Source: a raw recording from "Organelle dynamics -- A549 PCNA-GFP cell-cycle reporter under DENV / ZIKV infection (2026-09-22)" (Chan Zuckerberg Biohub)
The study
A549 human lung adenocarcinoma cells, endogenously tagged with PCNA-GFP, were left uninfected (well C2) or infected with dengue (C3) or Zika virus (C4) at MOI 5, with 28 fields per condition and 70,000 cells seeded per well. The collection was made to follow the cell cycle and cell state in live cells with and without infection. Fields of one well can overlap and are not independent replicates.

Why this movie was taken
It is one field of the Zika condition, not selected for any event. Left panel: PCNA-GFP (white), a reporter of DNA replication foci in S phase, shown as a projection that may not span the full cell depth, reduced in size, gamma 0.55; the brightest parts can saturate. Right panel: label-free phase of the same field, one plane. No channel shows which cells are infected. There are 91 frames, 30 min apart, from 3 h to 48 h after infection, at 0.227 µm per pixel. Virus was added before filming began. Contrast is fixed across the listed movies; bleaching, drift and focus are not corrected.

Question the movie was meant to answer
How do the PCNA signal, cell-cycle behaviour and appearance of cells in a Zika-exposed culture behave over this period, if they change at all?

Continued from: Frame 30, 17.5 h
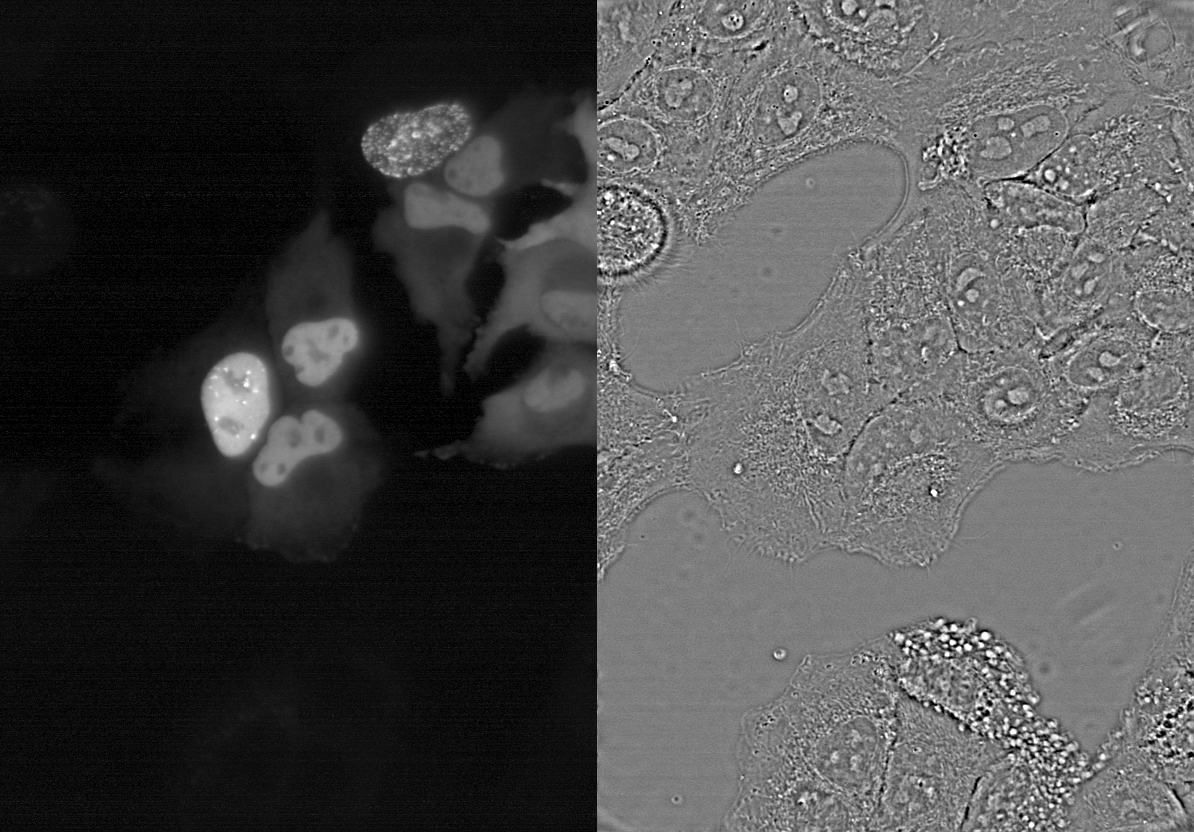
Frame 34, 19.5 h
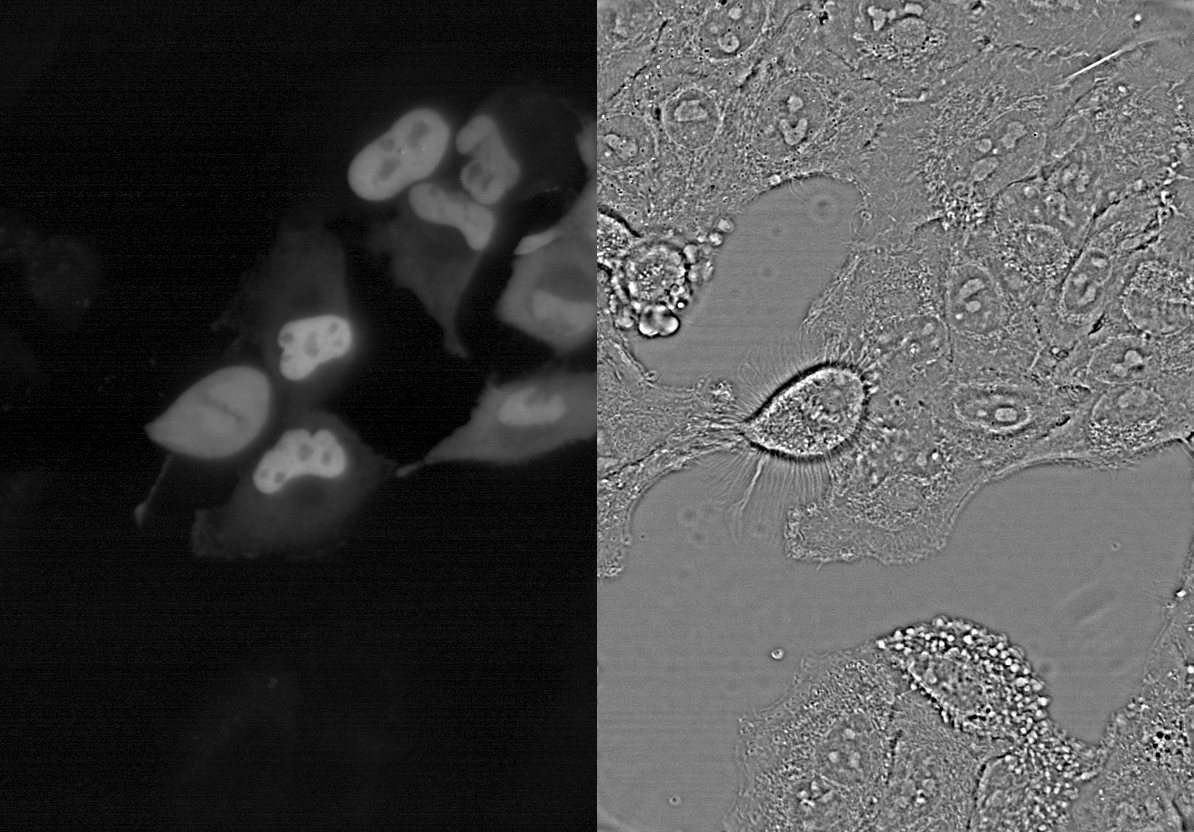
The long-replicating cell passes through G2 without arrest and is now in mitosis. Its last puncta are almost gone by 18 h, PCNA stays smooth through 19 h, and by 19.5 h the cell has rounded on retraction fibres with PCNA released throughout it. A dark band across the cell is probably the metaphase plate, where chromosomes exclude free clamp. G2 lasted about 2 hours, similar to the other cells.

The upper neighbour's foci grow coarser by 18.5 h, then most clamps unload within half an hour, leaving smooth PCNA and a few puncta. It is ending S phase or entering G2, about 12 hours after its first foci formed.

The newer upper daughters have smooth PCNA but become indented, one now deeply folded. The older daughters remain lobed and smooth, so they have not visibly begun S phase about nine hours after division. Postmitotic shaping or crowding now looks more plausible, though Zika remodelling remains possible.

The rounded cell at the opposite edge stays round through 18.5 h, then blebs vigorously; late division or death both fit until it respreads or fragments.

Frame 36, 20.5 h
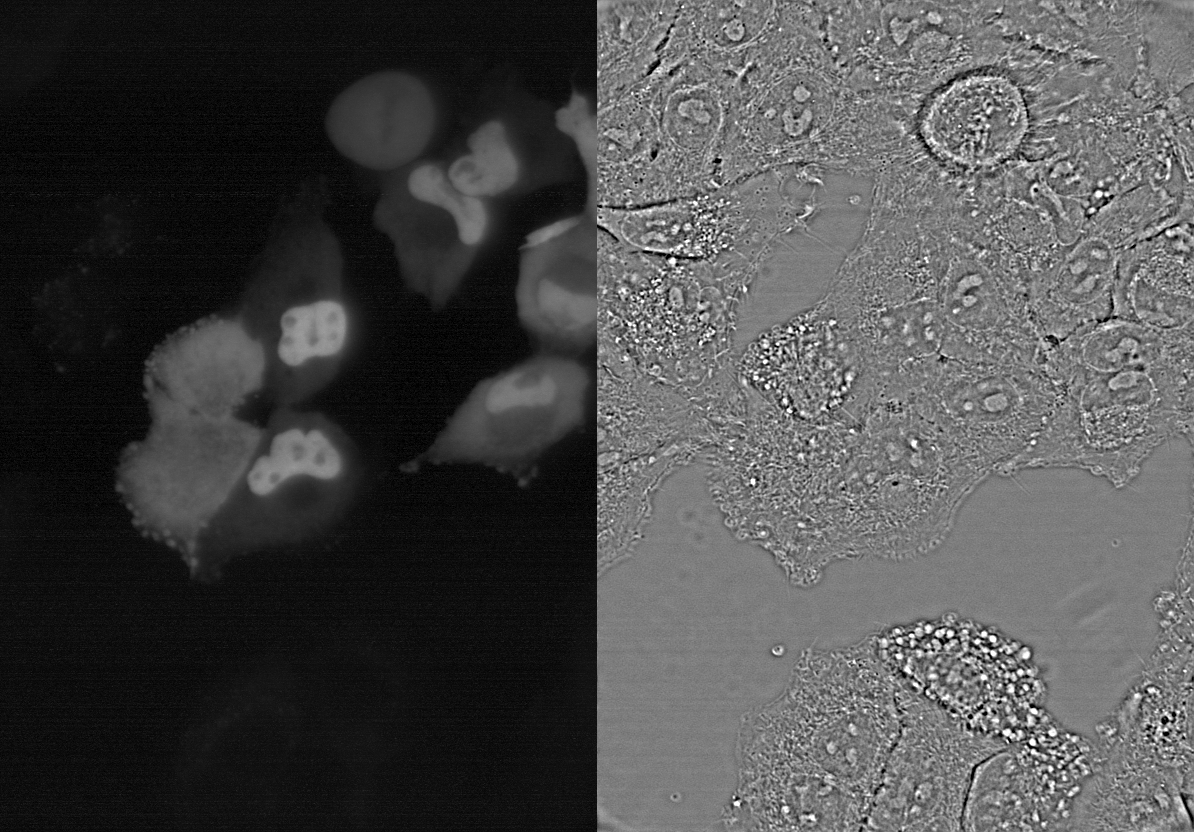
Mitosis is still running through to separation: the cell that took about 13.5 hours to replicate its DNA has now divided. Its metaphase figure becomes two blebbing halves joined at a furrow by 20 h, and by 20.5 h both daughters are spreading. PCNA is still even throughout them, with no distinct nucleus, so envelope re-formation and import have probably only begun.

The upper neighbour loses its last puncta by 20 h and is a sphere at 20.5 h, with released PCNA excluded from a band that is probably the metaphase plate. It was therefore in G2 rather than still replicating, for roughly 1 to 1.5 hours.

The blebbing cell at the opposite edge is replaced by two flattened, granular cells with visible nuclei, which favours late division over death.

The older daughters remain smooth and lobed, and the newer pair more sharply bent, with no replication foci. The lower blebbing bodies persist. Infection status remains unknown.

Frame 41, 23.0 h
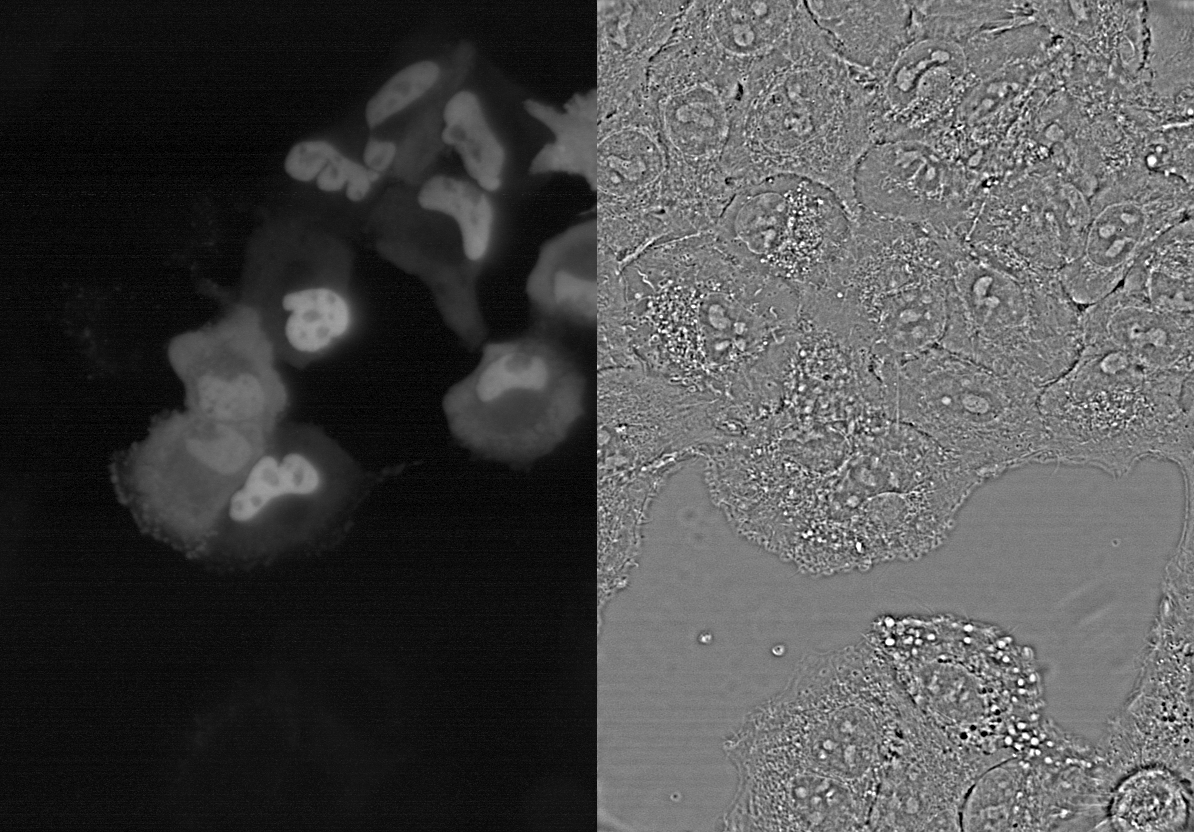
The upper cell completes mitosis, but its daughters rebuild irregular nuclei. It is blebbing and dividing at 21 h, and by 21.5 h PCNA fills two main nuclei and several small bodies between them. One nucleus is still deeply lobed at 23 h with a small body beside it; lagging chromosomes forming micronuclei would explain this, though thin connections between lobes could be missed. Lobed daughter nuclei also form in uninfected fields, so Zika need not be involved.

These nuclei concentrate PCNA within half an hour of division, whereas the lower daughters, separated by 20.5 h, show only faint nuclei from 21.5 h and still hold much cytoplasmic PCNA at 23 h. Import or nuclear retention therefore seems slower in that pair, not blocked across the culture. A Zika effect is possible but untested.

The older daughters remain without foci nearly 13 hours after division, probably in prolonged G1. The persistently blebbing pair in the lower island is calming: one cell is flatter, with a clear nucleus and nucleoli, as expected of a living daughter. Another cell, at the lower corner, is round by 23 h, probably entering mitosis.

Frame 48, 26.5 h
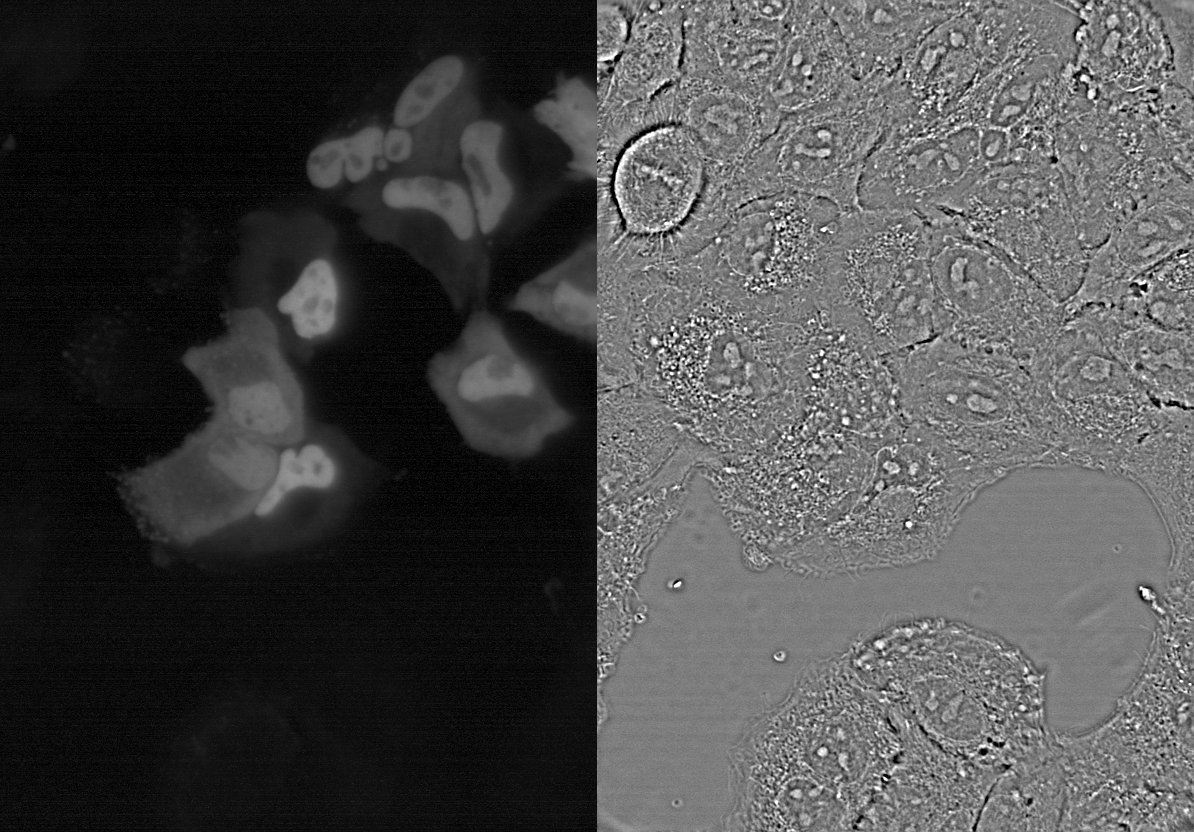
The PCNA-positive cells remain out of S phase, although the culture still divides. No nucleus forms foci from 23 to 26.5 h, including the oldest daughters, now about 16 hours past division. In uninfected companion fields some daughters resumed replication after 10 to 11 hours, though others also stayed smooth for 20 hours or more, so prolonged G1 or quiescence fits but is not peculiar to Zika. A cell without visible PCNA-GFP rounds up and aligns a clear chromosome plate by 26.5 h, so there is no culture-wide mitotic block.

The pair that separated by 20.5 h has more distinct, smoother nuclei, but six hours after division nuclear PCNA is only about two to three times the cytoplasmic level, against about eight in the oldest daughters at that age. Slow import or poor retention would explain this. The cell toward the open edge shows a similar distribution: it ruffles around 24 h, then spreads while keeping a bent nucleus beside a PCNA-poor zone. In other human cells Zika gathers remodelled ER into a compartment beside the nucleus (PMC13517270), but ordinary organelles could look alike.

The older lower nucleus narrows into a tail. The upper lobed nucleus keeps its small body, consistent with a micronucleus. The long-blebbing pair loses most of its blebs and spreads, completing a slow recovery from division.

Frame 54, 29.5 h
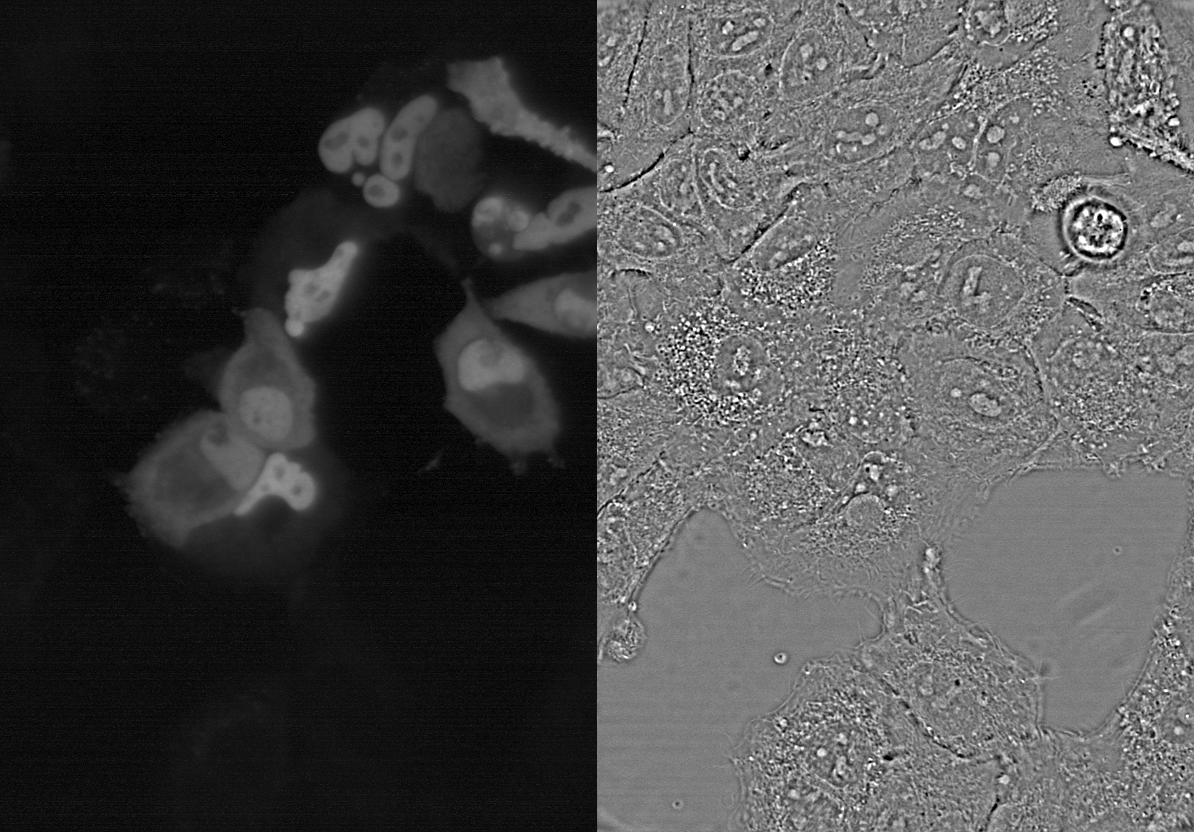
The first clear PCNA-positive death occurs in the upper pair, about 12 hours after that cell's division. Its bent nucleus is intact at 27.5 h and shrinks at 28 h as the cytoplasm pulls in. By 28.5 h the cell is granular, with PCNA in bright, separate bodies, and by 29.5 h it is a compact, refractile sphere. This rapid contraction and probable nuclear fragmentation fit apoptosis, without preceding S-phase foci or mitotic rounding. Zika could be responsible, but infection status is unknown. The sister remains intact, with a bright bud or adjoining body from 27 h.

In the open-edge cell and the lower-left cell of the slow-import pair, rounded PCNA-poor zones are now clearer beside indented nuclei. Zika-remodelled ER is a stronger candidate here, though unproven. The surviving nuclei show no foci.

The cell with the chromosome plate is no longer rounded by 27 h, and another rounds briefly at 28.5 h, so mitosis probably continues. At the upper edge, a PCNA-positive cell retracts into a ragged strip, its fate unclear.

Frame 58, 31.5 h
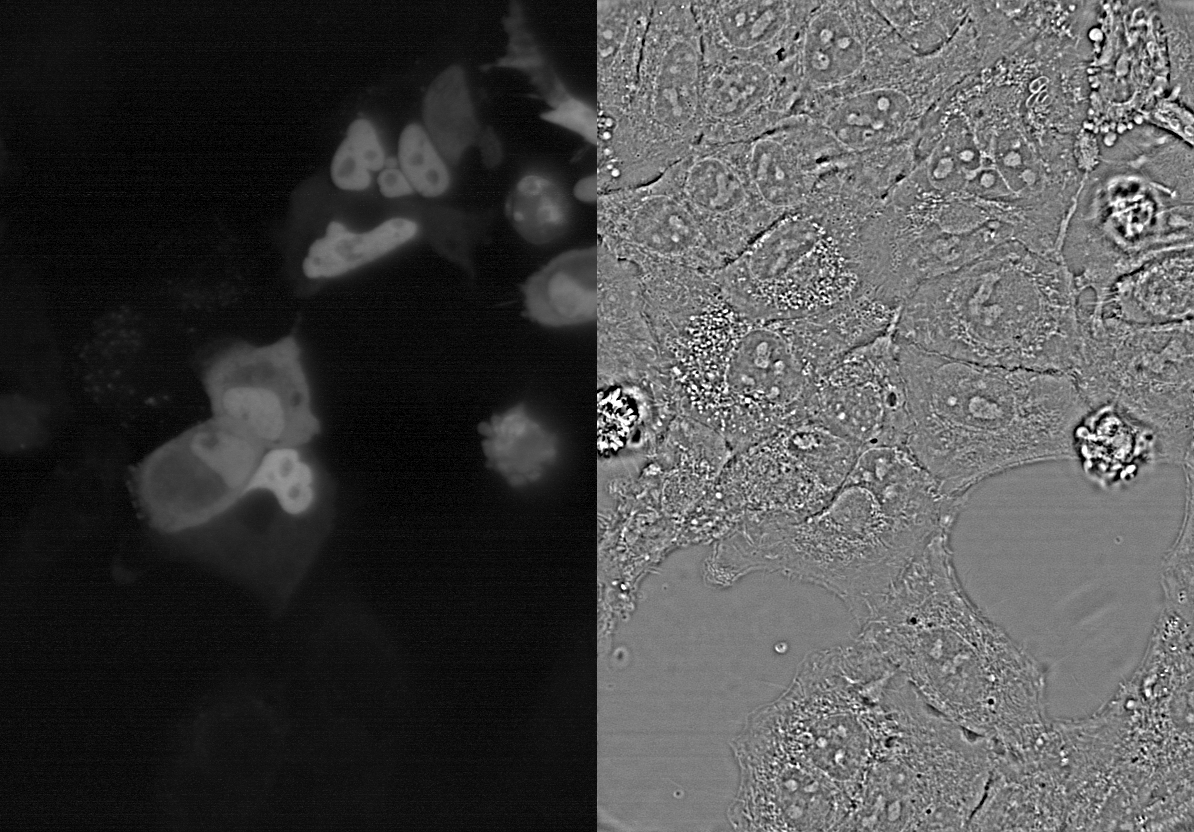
Cell death is now spreading to a second PCNA-positive cell, the open-edge cell whose bent nucleus lay beside a large PCNA-poor zone. It is spread at 29.5 h, but by 30 h its body has pulled in with ragged blebs and its nucleus is small and bright. From 30.5 h it is a rounded, vigorously blebbing mass with no distinct nucleus. Collapse within half an hour, with nuclear shrinkage, fits apoptosis better than mitosis; blebbing alone would not decide it, because the lower daughters blebbed for about 20 hours and lived. That this cell had the suspected remodelled-ER zone fits a Zika effect, but one cell cannot establish it.

At the opposite edge, a cell with faint PCNA-GFP contracts by 31 h and is compact and refractile by 31.5 h, possibly another death. The first dying cell stays round, with PCNA still in separate bodies.

The slow-import pair survives with substantial cytoplasmic PCNA 11 hours after division, and its lower-left cell keeps its PCNA-poor zone. No surviving nucleus shows replication foci. The upper-edge cell retracts further into thin strips.

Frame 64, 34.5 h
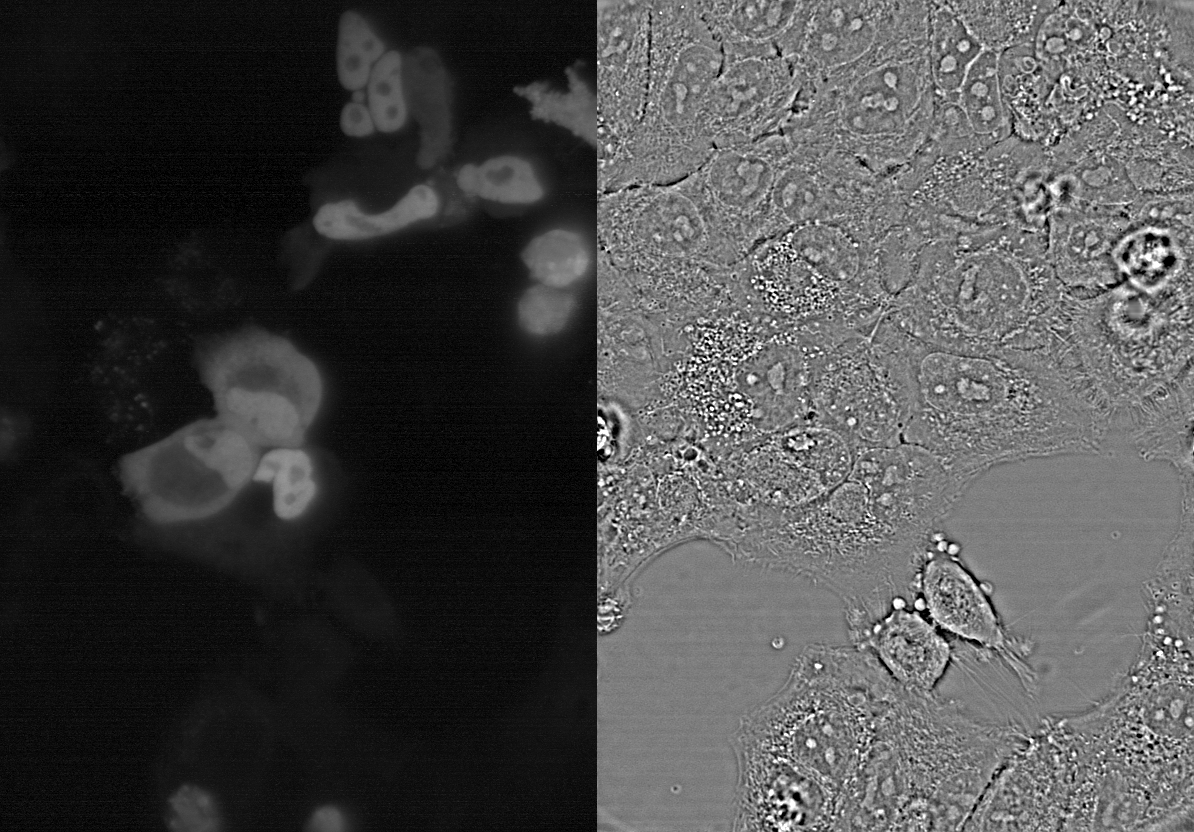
Death now takes a third PCNA-positive cell, and it is the sister of the second. Both came from the edge cell that divided at 16 h, and both had crescent nuclei, PCNA-poor zones and much cytoplasmic PCNA. This one is spread with an intact nucleus at 31.5 h, a blebbing mass by 32 h and a rounded body by 33.5 h, so the sisters collapsed about two hours apart. The open-edge sister stops blebbing by 32 h but stays rounded without dividing or respreading, which strengthens death over mitosis. The first dying cell swells out a faint PCNA-filled balloon by 32 h and then loses most PCNA by 34.5 h, consistent with late membrane rupture.

Both members of the slow-import pair now show a PCNA-poor zone beside a displaced nucleus, clearest in the lower-left cell. They remain attached, so this state does not immediately kill. Zika-remodelled ER is plausible, but vacuoles or other organelles could contribute.

From 34 h compact, refractile bodies with clumped signal also come into view at the lower edge, probably dead cells whose collapse lies outside the field. A nearly PCNA-GFP-negative cell between the gaps retracts by 34 h and is replaced by two blebbing bodies at 34.5 h, probably daughters; respreading would confirm division. No surviving nucleus shows replication foci.

